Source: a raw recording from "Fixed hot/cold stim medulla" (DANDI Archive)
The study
Live larval zebrafish were imaged by two-photon microscopy while the water flowing past them was warmed and cooled, to ask how medulla neurons represent hot and cold. Hindbrain planes were recorded one after another, each during its own run of the same roughly 18 min temperature sequence.

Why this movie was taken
It is one plane (index 6) of that collection, not chosen for what it shows. Fish 94, 5 days post fertilisation, nac -/-; Elavl3-H2B:GCaMP6s. The calcium indicator is in neuronal nuclei: each small spot is a nucleus, brighter when its neuron is active. One grey panel, aimed at the medulla but possibly including neighbouring regions; it may be rotated or mirrored. 0-1068 s, 171 frames, each a 6.3 s average, so faster events are blurred; 0.893 µm pixels, lightly smoothed, fixed contrast, no motion or bleaching correction. Speckle is photon noise; focus may drift. Approximate temperatures: about 24.7 °C to 31 s; 19.3 by 81 s; 24.8 at 109-141 s; 30.0 by 169 s; 28.5 by 197 s; 32.7 by 229 s; near 31.8 to 307 s; 19.3 by 417 s; 18.3 by 501 s; 24.7 by 549 s, held to 628 s; about 31.3 at 665-734 s; 25.6 by 813 s; 24.4 by 871 s; 19.0 by 923 s; near 18.4 to 973 s; 28.4 by 1022 s; 25.4 by 1053 s; 28.3 at the end.

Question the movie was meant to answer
Does activity of nuclei in this plane vary with water temperature, and if so which nuclei, where and when?

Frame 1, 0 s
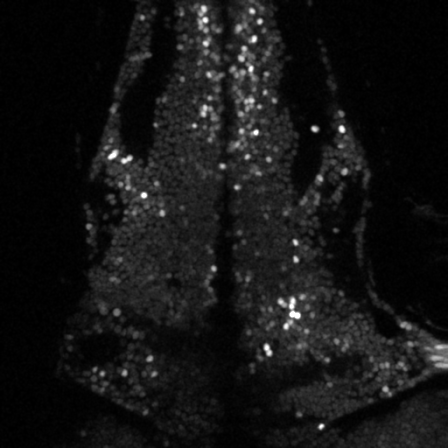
The hindbrain neurons here sit at a water temperature of about 24.7 °C, before the first cooling, so this frame is a baseline rather than a response. The tissue is two halves packed with neuronal nuclei on either side of a dark midline. Its narrow end is probably caudal medulla, and its wide end probably approaches the cerebellum. Dark lateral zones would be neuropil or fluid spaces, which lack labelled nuclei.

In other larval zebrafish work, trigeminal sensory neurons carry temperature signals into the hindbrain, where different cells respond to warming, to cooling or to the rate of change, and this activity influences swimming. Firing lets calcium into the neuron, and nuclear GCaMP6s reports it with a lag of seconds. The coming cold and hot steps ask which nuclei follow temperature.

Most nuclei are dim, consistent with low activity. Brighter ones are a minority: many flank the midline in the narrow part on both sides, small groups lie at the lateral margins, and a tight cluster sits in the wide part on one side only. That asymmetry may reflect a tilted plane cutting different depths. A bright nucleus could be firing, or simply hold more indicator or resting calcium; only changes over repeated cycles can separate these.

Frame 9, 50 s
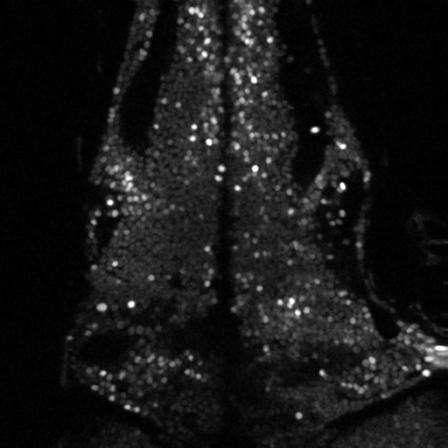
The hindbrain neurons have just entered the first cooling ramp, probably to about 22-23 °C, and a modest rise in activity may be starting. Between 31 and 50 s, scattered nuclei brighten while staying in place: several beside the midline in the narrow part, a few in a transverse row on one side, and single cells at the lateral margin and near the wide end. Cooling may excite cold-responsive neurons through trigeminal input, but spontaneous firing or arousal would look similar in a single ramp, and many neighbours stay dim.

The much larger change came earlier, by about 19 s, while the water was still steady. Whole groups of nuclei were replaced and tissue outlines shifted, so the plane probably settled to a different depth. The 0 s frame is therefore a poor baseline; 25-31 s is better. The fading of the one-sided cluster and of the lateral bright nuclei cannot be read as neurons falling silent.

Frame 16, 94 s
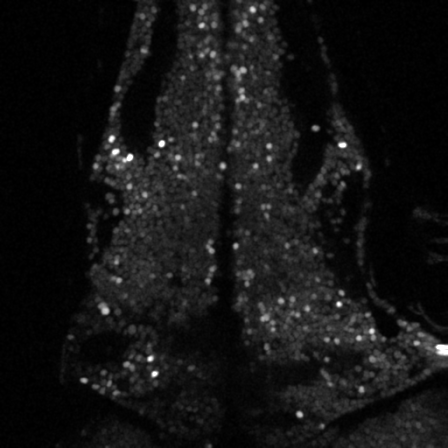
The first cooling now looks like a real drive on hindbrain neurons. As the water falls toward 19.3 °C, paired columns beside the midline in the narrow part, the lateral groups and part of the wide region brighten on both sides, strongest around 75-82 s. The decline begins as soon as rewarming starts: by 88 s, while most nuclei still hold position, fewer are bright in the columns and in both lateral groups. A smaller set rises by 88-94 s: one nucleus at the inner edge of a lateral dark zone, a few in the adjacent lateral group, and two near the wide end.

The water at 94 s is probably near 22 °C, much as at 50 s, yet far fewer nuclei are bright. Indicator lag would prolong the cold signal, so many of these cells may follow falling temperature rather than absolute cold; adaptation or a passing arousal could look similar. From 88 to 94 s nuclei rearrange in the narrow part as well as the wide part, so a depth shift adds to the loss, and the midline decline is probably smaller than it looks at 94 s. The late risers may be warming or cooling-offset cells, but the same shift could have brought some into view.

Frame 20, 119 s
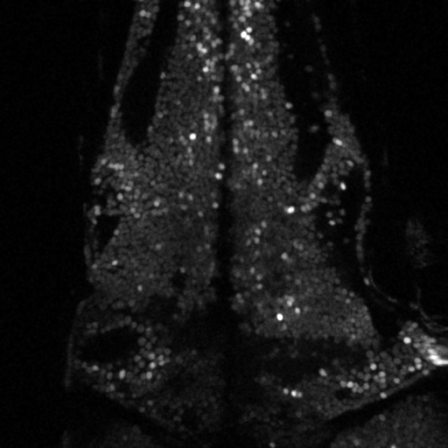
The hindbrain neurons pass through the end of rewarming into steady water near 24.8 °C, and no warming response can be separated from the moving plane. At 101 s, groups of nuclei beside the midline and in the wide part of one half look brighter than at 94 s. But the dim nuclei around them change in the same step, and the view returns toward that of 13-75 s, so many of these are the cells already bright during cooling coming back into the plane. The columns now hold roughly as many bright nuclei as just before the cooling, so they have probably fallen back close to baseline. The lateral groups stay well below their cold peak in this more familiar view, which supports a real loss of cold drive. The lateral risers of 94 s dim by 101 s, but the same shift leaves their duration unknown.

From 107 to 113 s the plane moves further: lateral spaces change shape, a nucleus-poor band at the wide end broadens, and a different population appears beyond it, so turnover there is not activity. Between 113 and 119 s one nucleus in the wide part brightens as its neighbours fade. Midline columns in the narrow part stay bright on both sides, perhaps reflecting baseline activity, slow indicator decay or newly sampled cells.

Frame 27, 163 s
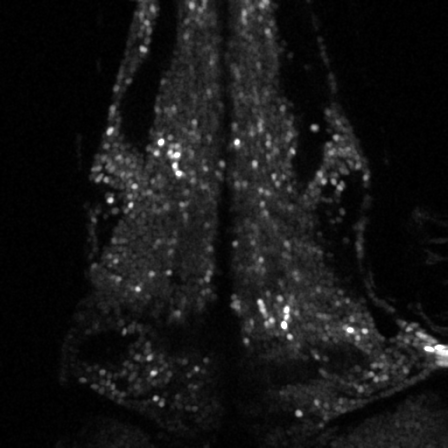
The hindbrain neurons sit in steady water near 24.8 °C until about 141 s, and their activity pattern barely changes to 138 s. The bright midline columns persist on both sides, making slow decay of a warming response less likely than tonic activity, higher indicator content or newly sampled cells.

Then the water heats, and a compact group beside the inner end of one lateral dark zone stands out by 157 s and brightens further by 163 s, at probably 28-29 °C. Nuclei in the wide part of the other half also intensify over that step. Warm-driven input, probably relayed from trigeminal neurons, could recruit such clusters, although arousal or attempted swimming could too.

Their first appearance is ambiguous: nuclei smear lengthwise at 151 s, and by 157 s the midline columns have largely gone and outlines at the wide end have shifted. Heating may itself be moving the focal plane, so the 157-163 s rise, with outlines more alike, is the better evidence, and the lost columns are not evidence of inhibition.

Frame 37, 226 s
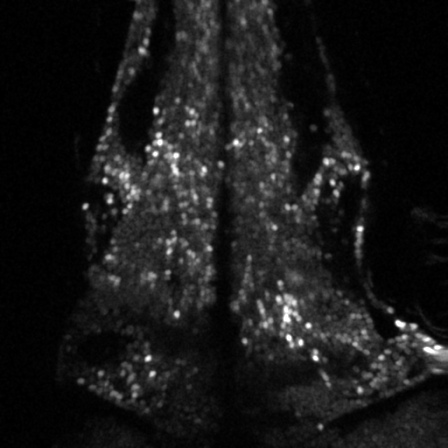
The hottest step so far, from 28.5 °C at 197 s toward 32.7 °C, probably recruits more hindbrain neurons. In the wide part of one half, the active cluster loses brightness by 195 s as the water cools slightly, recovers by 207 s, and gains neighbouring bright nuclei by 214 s. Because outlines at 207-214 s closely resemble those at 163 s, this growth is the best evidence for heat-driven activity, whether relayed sensory input or arousal.

The compact group by the lateral dark zone stays bright throughout, so its neurons may sustain their response near 28-30 °C, although high resting signal remains possible.

By 226 s, many more nuclei are bright in both halves and both lateral groups, which could be strong or noxious heat drive. But a new strand of nuclei appears beside the midline and bright cells at the narrow end vanish, so the plane has shifted again and some of these cells are newly sampled.

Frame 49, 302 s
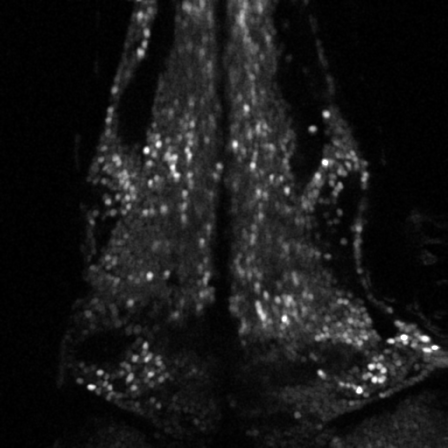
The hindbrain neurons are held in hot water near 31.8 °C, and their responses seem to divide into sustained and declining. The compact group beside the lateral dark zone stays bright through the hold, so these cells may report heat itself rather than its rise, although a high resting signal is still possible. The cluster in the wide part of the other half is strong at 226-251 s and weaker by 302 s. A similar lateral ring of nuclei is in view at 251 and 302 s, which makes those frames more comparable, so this decline could be adaptation or waning arousal.

By 302 s, narrow columns flanking the midline stand out on both sides. In other larval zebrafish work, hindbrain neurons form longitudinal stripes by cell type. These columns may have been recruited together, perhaps with attempted swimming, but they were absent at 289 s and the view changed as well. The midline strand seen at 226 s disappears, returns by 276-289 s and goes again, so the plane is moving back and forth and few single cells can be followed throughout. Even so, every frame from 226 to 302 s holds more bright nuclei (about 145-240, most near 245 s) than the same region at 201-207 s (about 125). Heat therefore probably did recruit more neurons, and the number then eased back in steady heat.

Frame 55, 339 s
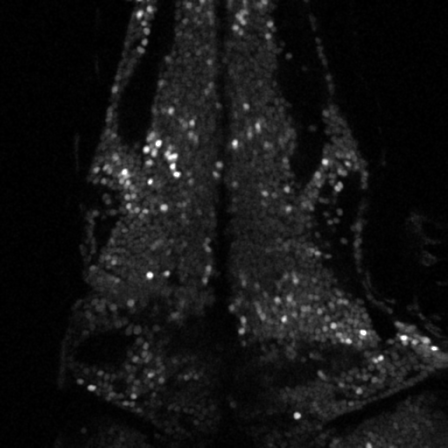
The heat hold ends near 307 s and the water cools to perhaps 28 °C, and many hindbrain neurons quieten. The columns flanking the midline fade over 308-339 s while the main outlines hold, so loss of heat drive or waning arousal is plausible, with some depth creep.

The fade is not simultaneous. A small midline patch brightens on one side at 308 s, and its counterpart across the midline rises at 320-327 s and mostly fades by 339 s. Thermal drive alone would not predict this switch of sides. In other larval work, an anterior hindbrain circuit alternates between sides, biases turning, and switches faster in warmer water (PMC10171858), so these may be motor-related cells; lengthwise smearing at 302 and 320 s hints at movement.

The compact group by the lateral dark zone holds its brightness to 339 s despite the cooling; an apparent rise at 333 s only restores its 314 s level after smeared frames. At about 28 °C it may still be above threshold, or its calcium may clear slowly. One nucleus at the wide end flares from 333 s. It also flared in warming water at 163-201 s, and it stayed visible but dim between, so it is probably spontaneously active rather than cooling-driven.

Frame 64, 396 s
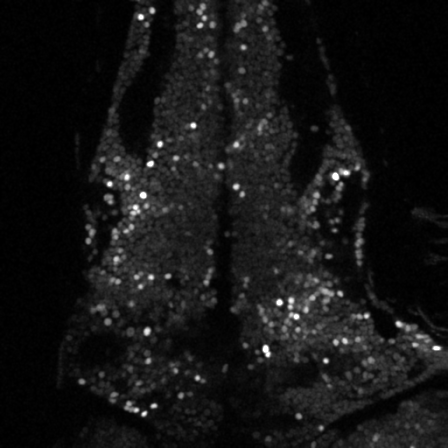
Hindbrain neurons are cooling from roughly 28 to perhaps 21-22 °C, and some cells look recruited by cold, though the plane is also creeping in depth. The best evidence is between 390 and 396 s, when outlines match: nuclei in the lateral group on one side and in the wide part of that half brighten. By 390 s, more nuclei also stand out beside the midline in the narrow part, partly recalling the first cooling. Cold or falling-temperature input could drive these cells, but arousal remains possible.

The compact group by the lateral dark zone thins after 352 s, leaving only a few bright nuclei by 377 s. Delayed loss of heat drive is possible, yet the surrounding nuclei rearrange, especially from 364 to 377 s, so some members probably left the plane. One member, at the edge of the dark zone, stays bright as the water turns cold, so not every cell there depends on heat. A pair beside the midline that appears by 377 s has the same ambiguity.

The lone wide-end nucleus dims at 358-364 s, flares again at 370-377 s and then settles lower, all without moving. These fluctuations during one smooth cooling fit spontaneous firing.

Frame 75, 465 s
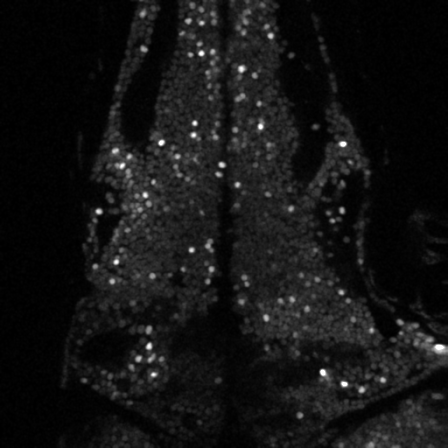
Hindbrain neurons finish the fast cooling, to about 19.3 °C by 417 s, then stay in slowly deepening cold, and many seem driven by the fall rather than by cold itself. While outlines match from 396 to 421 s, the lateral group on one side and the cluster in the wide part of the other half brighten, clearly by 408 s. Both weaken from 427 to 440 s and are much reduced by 465 s, although the water is no warmer.

This second cooling strengthens the falling-temperature idea from the first. The neurons probably receive phasic cold input or adapt to it, though waning arousal could look similar. Depth creep also contributes to the loss: from 427 s nuclei in the wide cluster rearrange, and by 465 s a lateral ring of nuclei has partly left the plane.

Meanwhile more nuclei stand out beside the midline in the narrow part by 452-465 s, on both sides. They may be cells that sustain firing in cold, but that creep makes new sampling equally possible, as for the small groups appearing near the wide end.

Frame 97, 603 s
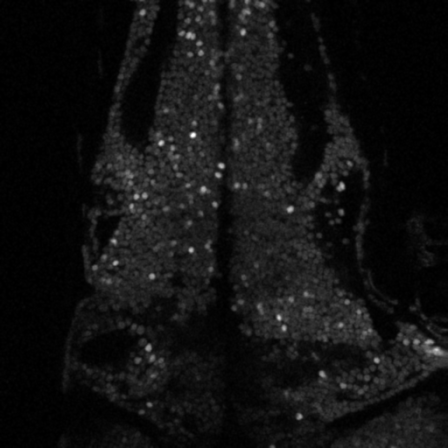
The hindbrain neurons now give the best sign yet of activity sustained by cold. Many nuclei beside the midline in the narrow part, in one lateral group and at the wide end stay bright from 465 to 503 s near 18.3 °C. Once rewarming starts at 501 s they fall together: the number of bright nuclei drops from about 90 to 55 by 515 s and to about 35 by 540 s, leaving the plane at its quietest so far, 20-35 bright nuclei near 24.7 °C. Most positions match from 503 to 521 s, which weakens my new-sampling explanation and my emphasis on falling temperature alone. Some cells probably hold their firing in cold and lose it, or are inhibited, on warming, although waning arousal could contribute.

One nucleus beside the midline does the opposite: it rises by 521 s, stays bright to 559 s and fades by 578 s in steady water, as expected of a warming or cold-offset cell. A lateral pair, bright since about 465 s, outlasts its neighbours into rewarming and is gone by 552 s.

A midline pair barely follows these temperatures, suggesting tonic activity or high indicator content. By 603 s, in steady water near 24.7 °C, scattered nuclei at the narrow end and wide part brighten again, probably from spontaneous activity or slight refocusing.

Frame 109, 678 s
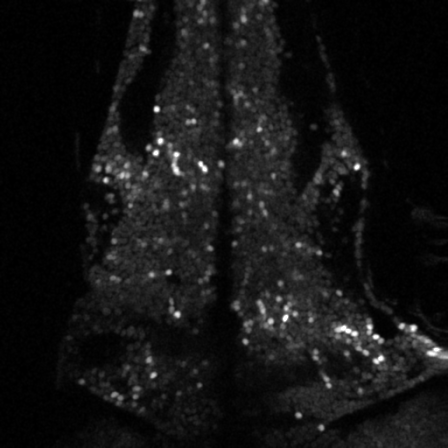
The hindbrain neurons meet the second heating, and the two groups recruited by the first respond again, which strengthens the case for heat drive. In steady water to 628 s activity changes little. By 641 s, at perhaps 27 °C, nuclei beside the inner end of the lateral dark zone brighten, as do a few in the wide part of the other half, while many outlines still resemble 628 s.

By 653 s the lateral spaces have changed shape and other nuclei have entered the view, so much of the wider brightening could be new sampling. The return of a similar view with heating also means that the repeat is not fully independent of focus.

From 666 to 678 s, near 31.3 °C, outlines match better. A chain of nuclei at the outer edge of the wide part intensifies, and a few join the compact group, probably from continuing recruitment plus indicator lag. Two small groups near the wide end flare at 666 s and fade by 678 s, so activity there is not simply tracking temperature; arousal or swimming-related firing could contribute.

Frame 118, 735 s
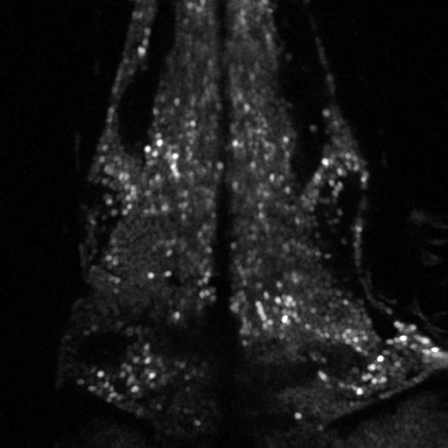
The hindbrain neurons spend this interval in nearly steady heat near 31.3 °C, and activity builds slowly instead of adapting. Bright nuclei increase from about 100 at 678 s to about 145 by 735 s, mainly in the wide part and lateral groups of the half opposite the compact group. The two heat-recruited groups hold: the core of the compact group by the lateral dark zone stays bright from 678 to 735 s, and the cluster in the wide part of the other half gains bright nuclei by 697 s and still has them at 735 s. This weakens my earlier suggestion that the cluster adapts during heat, since its decline in the first hold could have been a focus change. These cells probably receive sustained or accumulating heat drive, although prolonged arousal would look similar, and depth creep since 678 s could add newly sampled cells.

The chain at the outer edge of the wide part breaks up by 691 s, but surrounding nuclei rearrange too, so lost firing is not established. At 704 s the plane briefly shifts and then largely returns; lengthwise smearing at 697 and 729-735 s hints at movement, perhaps attempted swimming. Several nuclei in that half's lateral group flare at 729 s and partly fade by 735 s, without any temperature step to explain them.

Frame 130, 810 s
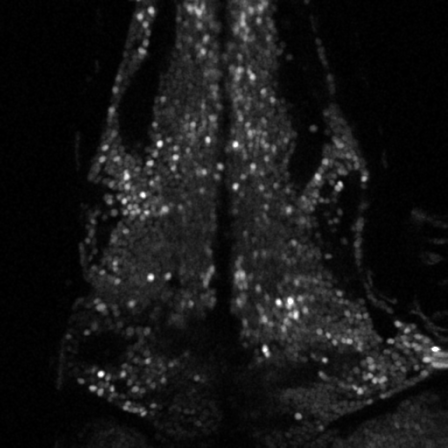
Hindbrain neurons cool from about 31.3 to 25.6 °C, and the compact heat-recruited group by the lateral dark zone quietens late. Its core stays bright to 766 s, thins from 773 to 785 s at perhaps 27-28 °C, and has only a few bright nuclei by 810 s. A delayed decline also followed the first heat hold, as expected if heat drive falls below some level while indicator calcium clears. But surrounding nuclei rearrange between 760 and 785 s, so depth creep repeats along with it and may remove some members.

The wide-part cluster loses its elongated strand by 798 s, yet other nuclei there are bright at 810 s, so its activity does not simply track heat.

As these fade, more nuclei stand out beside the midline in the narrow part from 785 s, and a midline patch near the wide part grows on one side from 773 s. They may be driven by falling temperature, but the same creep could have brought them into view. One nucleus in the opposite half stays bright throughout. It was bright through the first heating and early cooling and dimmer at 18-25 °C, so it is probably a slow warmth-related cell rather than a tonic one, although depth changes accompany temperature.

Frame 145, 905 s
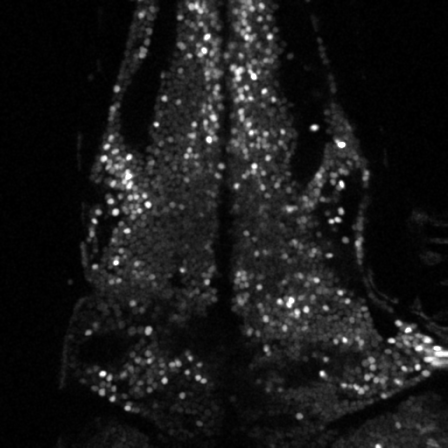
Hindbrain neurons respond to a third cooling, the clearest evidence so far for cold or falling-temperature drive. From 829 to 873 s, as the water settles near 24.4 °C, much of the earlier activity subsides, although the plane still creeps in depth. The warmth-related nucleus I singled out dims in steps over 829-854 s. Fast cooling then begins. A small rise is present by 880 s in the lateral groups and in the midline columns of the narrow part. By 892 s, at perhaps 22 °C, nuclei in one lateral group stand out most, but the columns reach half of their rise at the same time, about 897-898 s, on both sides. The wide-part cluster follows some 10 s later. By 905 s, probably near 21 °C, the plane holds well over twice as many bright nuclei as at 873 s.

Outlines match well from 873 to 892 s and largely to 905 s, and many nuclei brighten in place, so refocusing explains little of this. The lateral groups and columns probably share an early cold input, while the wide-part cluster may have a higher threshold, more relay steps or slower integration; arousal spreading through the hindbrain could look similar. Phasic and sustained cold responses cannot be separated mid-ramp.

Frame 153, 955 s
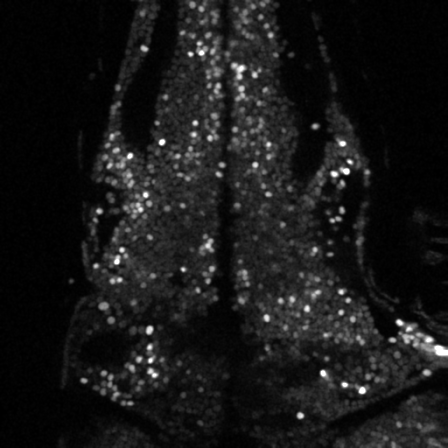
The hindbrain neurons finish the fast cooling, to about 19.0 °C by 923 s, then stay near 18.4 °C, and their cold responses separate in time. The lateral group that stood out early is strongest through 924 s, then fades in place to 955 s although the water is no warmer. This fits drive by falling temperature or rapid adaptation. The midline columns in the narrow part and the wide-part cluster hold longer, to about 936-942 s, then thin; waning arousal could also explain the decline.

A compact one-sided midline patch in the wide part starts later, by 924 s, peaks near 942 s and is still bright at 955 s. Smaller clusters nearer the wide end strengthen on both sides over the same period, so only the core of the patch is one-sided. Its neighbours stay in place, so this is probably firing, perhaps tied to deep cold or delayed motor activity. A few nuclei in the opposite half's lateral group also stay bright.

The columns' partial fading in steady cold weakens my sustained-cold reading for many of them. Turnover toward the wide end may still include depth creep.

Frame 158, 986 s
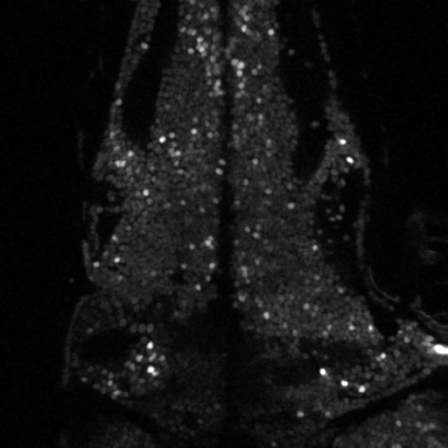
The hindbrain neurons stay partly active in steady cold, then many quieten as the third rewarming begins. Columns flanking the midline in the narrow part and one lateral group hold near 18.4 °C to 974 s, where an adjacent pair of lateral nuclei even brightens. Many of these dim by 980 s and more clearly by 986 s, at perhaps 20-22 °C. The positions of most nuclei match, so cold drive has probably been withdrawn, or inhibited by warming, while nuclear calcium clears. A fall this early in the ramp partly restores sustained cold activity, which my last note played down, although waning arousal could coincide. Slight refocusing may contribute at the lateral margin and wide end.

One nucleus at the inner end of a lateral dark zone does the opposite: it fades in steady cold by 967-974 s, returns at 980 s and stays bright at 986 s, with a few neighbours joining. It could be a warming or cold-offset cell, but its brightness at 955 s in cold argues against a purely thermal response.

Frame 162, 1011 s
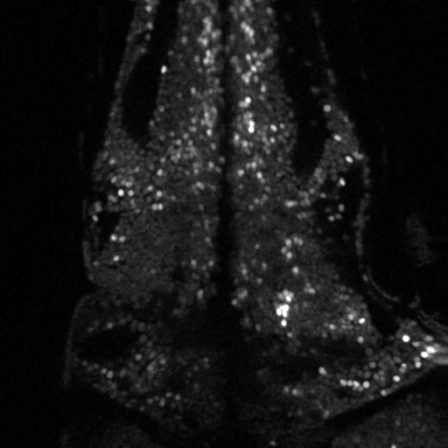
The hindbrain neurons respond to the third warming in two phases, the first easier to interpret. At 993 s, near 22-23 °C, several nuclei in one lateral group flare while the midline columns keep dimming. Neighbouring nuclei hold position, so this is probably firing driven by rising temperature, cold-offset rebound or a brief motor bout. This group probably also brightened in cold, so calling it purely cold-driven now looks too simple.

By 999 s the flare is gone, but the surrounding nuclei have rearranged, so the plane has shifted and silencing is unproven. The nucleus by the lateral dark zone is lost at the same step, leaving its warming response untested.

By 1005 s, at about 27 °C, midline columns on both sides and a wide-part cluster are bright, though new sampling contributes. From 1005 to 1011 s outlines match: the cluster stays bright, and some midline nuclei and a chain near the wide end intensify. Warm-driven recruitment is plausible there, as is arousal; lengthwise smearing at 1005 s hints at movement.

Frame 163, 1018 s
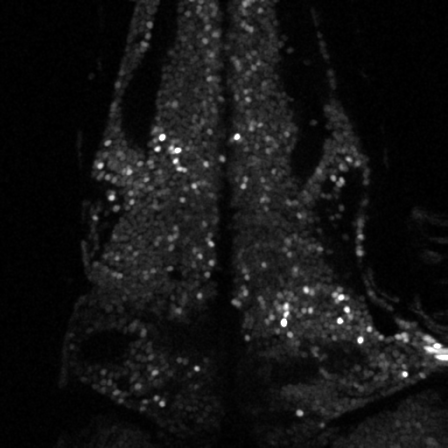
The hindbrain neurons are near the top of the third warming, probably at 27-28 °C, and the compact group beside the inner end of the lateral dark zone reappears, as it did at about this temperature in both earlier heatings. Several of its nuclei are now far brighter than their neighbours, along with one nucleus across the midline. A third return fits heat-driven input.

The test is weak, though, because the plane changed in the same step: the dim nuclei around the group rearrange, the midline columns of the narrow part largely vanish, and the chain near the wide end is gone. Warming probably shifts the tissue to a similar depth each time, so the group could be partly revealed rather than recruited, and the lost columns do not show inhibition.

The wide-part cluster in the other half keeps a bright core while different bright nuclei appear lateral to it. Continued heat drive or arousal is plausible there, but new sampling could supply the added cells.

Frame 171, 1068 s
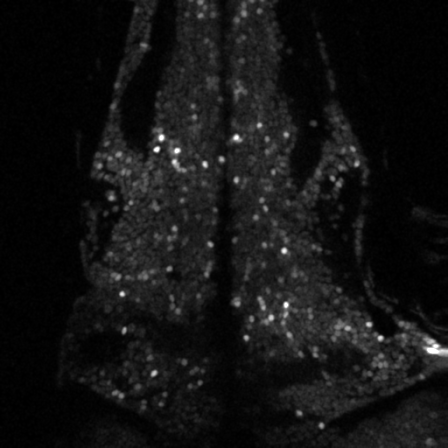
The hindbrain neurons pass the third warming peak, cool to about 25.4 °C by 1053 s and begin warming again, and many cells follow the cooling half of this. In the half containing the compact group, a short chain of wide-part nuclei appears by 1024 s, peaks at 1030 s, dims over 1037-1049 s and is lost in the background by 1055 s. The wide-part cluster opposite also thins, and its brightest nucleus holds until 1055 s, then fades. Many neighbours stay in place from 1030 to 1049 s, so brief warm drive followed by calcium clearance is plausible, as is passing arousal.

The compact group also responds, though less than the chain. Its brightest nuclei sit near the display ceiling and cannot show small changes, but others weaken from 1024 to 1049 s, reach a low at 1055 s and brighten again by 1062-1068 s. One inner nucleus falls to less than half its displayed brightness and recovers fully. This follows the dip and favours heat-driven firing over a fixed resting signal. A view change and smearing at 1055 s deepen the low, so part of it is optical.

At 1068 s, scattered nuclei brighten in both halves, as rewarming might produce. Rearranged neighbours there suggest a depth shift, leaving this wider response unconfirmed.

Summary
In larval zebrafish, hindbrain neurons are known to receive temperature signals relayed from trigeminal sensory cells and to influence swimming. Here, nuclear GCaMP6s reports their activity with a lag of seconds.

Cooling repeatedly recruited neurons. Midline columns, lateral groups and wide-part cells all brightened in the first cooling (peak 75-82 s), lateral and wide-part cells most in the second (402-421 s), and all again in the third, from about 91 bright nuclei at 873 s to 250 by 917-942 s. Some cells faded in steady cold, whereas others held until rewarming (503-521 s, 974-986 s). Rewarming left the plane at its quietest, with only 20-35 bright nuclei near 540-560 s.

Heating brought up a different set: a compact group beside one lateral dark zone, at 157-163, 641 and 1018 s, with a wide-part cluster opposite. Activity grew slowly through the second heat hold (678-735 s).

The tissue probably shifted in depth as temperature changed, so hot frames (226, 1068 s) resemble each other and differ from the cold frame (905 s). Part of the apparent switching is therefore new sampling.

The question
Yes for the plane as a whole, only partly cell by cell. Cooling evidence is strongest: between 873 and 905 s, lateral, midline and wide-part nuclei brightened in place, and many dimmed in place at 503-521 and 974-986 s on rewarming. Some cells follow the fall (lateral nuclei, 924-955 s), while others hold in cold (465-503 s). Two neighbouring planes of this fish, and a plane from another fish, also peaked in all three coolings and fell to low activity after the two long cold periods, which argues against a focus accident.

Heat evidence is moderate. The wide-part cluster grew in place at 207-226 s. Compact-group nuclei that were dim but visible at 596-635 s brightened at 641 s, and several weakened toward 25.4 °C (1055 s) and recovered by 1068 s. Depth shifts and arousal still prevent a reliable cell-by-cell assignment; the midline columns were also bright at 0 s, at 24.7 °C.

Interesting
1. The wide-part cluster lagged the lateral groups and midline columns by roughly 10 s in the first cooling (about 65 versus 52-57 s) and the third (about 907 versus 897-898 s), but not in the second. This could mean a later relay, a higher threshold or slower integration. Confidence is moderate for the order, low for the cause. Faster volumetric imaging with trigeminal ablation would test it.

2. A midline patch brightened on one side at 308 s, then its counterpart at 320-327 s; another patch with a one-sided core outlasted the cold ramp (924-955 s). These may be turn-biasing populations, whose switching is known to speed up in warmer water (PMC10171858). Confidence is low, since this alternation was seen once. Simultaneous tail recording, and trials at constant temperature, would show whether it follows motor bias.

3. The compact group is largely one-sided, faded with a delay in longer coolings (from about 345 and 773 s) and weakened partly in the short final one. It could follow heat with a lag of tens of seconds, but its lead nucleus also stayed bright in cold water (396-503 s), and its one-sidedness may reflect a tilted plane. Confidence is low to moderate. Depth-corrected stacks with a calcium-insensitive nuclear marker, and varied dip lengths, would separate these.

